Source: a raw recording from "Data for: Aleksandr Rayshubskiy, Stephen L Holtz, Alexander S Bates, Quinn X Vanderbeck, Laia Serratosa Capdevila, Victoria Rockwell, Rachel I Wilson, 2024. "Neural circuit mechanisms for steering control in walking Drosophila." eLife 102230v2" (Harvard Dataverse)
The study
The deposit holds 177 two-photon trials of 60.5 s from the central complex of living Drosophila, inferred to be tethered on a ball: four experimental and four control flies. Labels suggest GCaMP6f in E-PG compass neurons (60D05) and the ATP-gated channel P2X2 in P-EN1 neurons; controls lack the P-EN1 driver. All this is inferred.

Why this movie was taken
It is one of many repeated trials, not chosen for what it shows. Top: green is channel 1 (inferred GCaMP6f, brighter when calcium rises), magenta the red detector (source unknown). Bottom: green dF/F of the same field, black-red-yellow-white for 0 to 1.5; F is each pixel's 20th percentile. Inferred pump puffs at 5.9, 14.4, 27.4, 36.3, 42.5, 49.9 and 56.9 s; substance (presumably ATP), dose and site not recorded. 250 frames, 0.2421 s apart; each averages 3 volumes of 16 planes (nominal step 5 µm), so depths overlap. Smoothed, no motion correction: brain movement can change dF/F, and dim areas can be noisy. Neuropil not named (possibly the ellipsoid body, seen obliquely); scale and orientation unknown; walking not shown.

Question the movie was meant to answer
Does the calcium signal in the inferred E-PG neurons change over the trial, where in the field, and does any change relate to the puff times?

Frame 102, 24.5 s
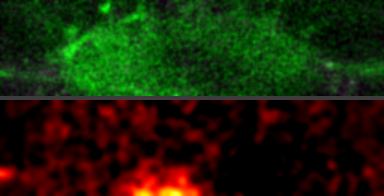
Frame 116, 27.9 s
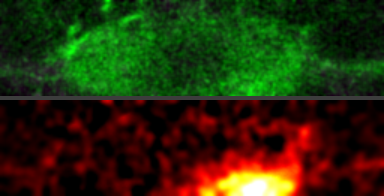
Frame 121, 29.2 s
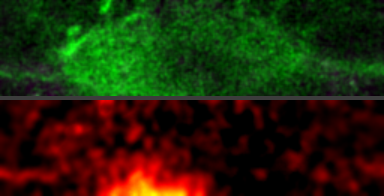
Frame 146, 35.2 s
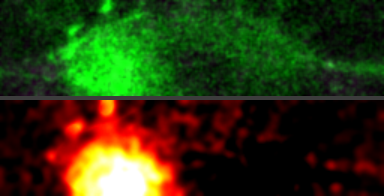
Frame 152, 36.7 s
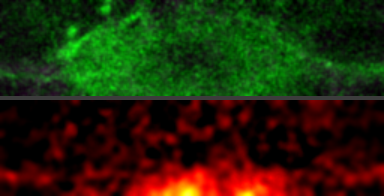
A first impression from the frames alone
Different fine processes light up depending on where in the lobe the E-PG focus sits. Seen: when the focus lies on the cut-off border under the inner strand-edged lobe (24.5, 29.2, 41.5, 53.7 s), the horizontal process beyond that lobe brightens. At the much stronger 34.5-35.2 s surge deeper in the same lobe, that process stays dark, and the upper stub and isolated spot beside the strand brighten instead. Scattered light from a bright lobe should scale with its brightness, so it explains this switch poorly. Inference: the processes belong to different E-PG subsets or wedges, so neurite activity maps bump position. The notes report co-brightening but not this switch.

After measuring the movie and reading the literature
Fine compass fibres follow activity position
In a fly's brain compass, some thin fibres beside the ring brighten according to where the moving spot of activity sits rather than how bright it is, and in one episode a fibre went dark while the lobe beside it was at its brightest.

E-PG compass neurons tile the ellipsoid body, and one bump of activity moves around it as the fly turns. Each cell also sends neurites to the protocerebral bridge and the gall (PMC9477501). The first reader noticed that thin processes beside the lobes do not all light up together.

First, the limits. The striking event, a process dark beside its brightest lobe, occurs in 1 of 8 left-focus episodes, and the process starts that episode bright. There is no clean exchange: the upper stub and spot are fitted as well by left-lobe amplitude as by position, so blurred lobe light may contribute there. At 34.5 s the process is fading, not dark; it drops out at 34.9-35.4 s.

The left process itself is convincing. With the left border about equally bright, it averaged 1.14 dF/F in border-focus frames and 0.11 in the surge, with unchanged tissue beside it. Chosen by rule, it is lit in 23 of 25 left-focus frames when the midline border is active, and in 3 of 8 when it is not. Region position explains 58% of held-out variance; lobe amplitude, total brightness and displacement explain none. Correlation with the border persists without the surge episode. Two of 11 midline-border episodes failed to light it.

In the five other movies, position adds to brightness and displacement in 17 of 25 processes and clearly in 4 of 5 movies; control fly01 hardly shows it. Three experimental flies contain processes with different preferred positions. Fly19 is strongest: five processes prefer different ring angles and two strands of one bundle are uncorrelated. Three upper strands are untuned. The pairwise bootstrap also passes for an untuned strand, so it is weak support.

Could processing have produced this? I measured the green panel, not the dF/F display. Depth averaging can merge fibres and hide out-of-plane ones, and movement in depth cannot be measured; neither readily explains dependence on bump position. Clipping in the surge (2.2% of pixels) understates the lobe.

The simplest account, about 80%, is that some strands contain neurites from a few neighbouring wedges. Wedge identity and gall destination are untested. The nearest work opened, the connectome, already ties each E-PG to a wedge. What remains new is activity in the fibres themselves; I found none reported, including in the passages read of the source paper. This is a new case of a known kind; original plane-separated stacks could test it.

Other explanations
Scattered or blurred lobe light: about 5% for the main left process, since it falls to baseline during the brightest surge with unchanged flanks. About 40-50% as a contributor to main stub and spot, where amplitude fits equally well.
In-plane motion: about 3% for main (R2 -0.15; holds in 226 still frames). In fly19 motion alone explains 0.34 of Lproc and 0.18 of Rupper, but sectors add 0.47 over motion plus total brightness in each. In fly01 Rproc, motion (0.17) explains more than sectors (0.13).
Movement in depth: not measurable in the projection; about 5%. It would have to follow bump position.
Puff effect or unexpected 60D05-LexA cells: about 5%. Control fly02 shows tuning without a P-EN1 driver and without a logged puff (puff times unknown); fly01 barely does.
Calcium delay: best lag 0-1 frame, against about 1.2 s dark (frames 145-149).

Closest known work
Nearest: PMC9477501 (opened in passages), the central-complex connectome. Each E-PG links one ring wedge to one bridge glomerulus and the gall; odd and even wedges target separate gall compartments, giving tiles 90 degrees apart. Same: neurites belong to wedges. Left as new: activity in fibres outside the ring, measured against bump position.
PMC5440168 (opened in passages): E-PG bump in the ring, its predicted bridge copies, and gall imaging during P-EN stimulation in dissected brains. It states gall arbors show no stereotyped pattern. No position-tuned fibres in the passages read.
PMC6283239 (opened in passages): E-PG naming and dorsal/ventral gall; anatomy only.
PMC10881393 (opened by keyword): nothing on E-PG gall fibres in the passages found.
PMC12279373 (opened in passages): source; ring sectors only.

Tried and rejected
First registration script failed and was redone. Unregistered maps of other flies showed motion stripes, so those movies were registered and retested. Rejected for the left process: left-lobe amplitude, total brightness and displacement. Rejected: a clean exchange between process and stub/spot. Withdrawn: an earlier count of 5 of 5 movies, because control fly01 hardly gains from position once brightness and motion are included. Ten literature searches found no paper reporting this.

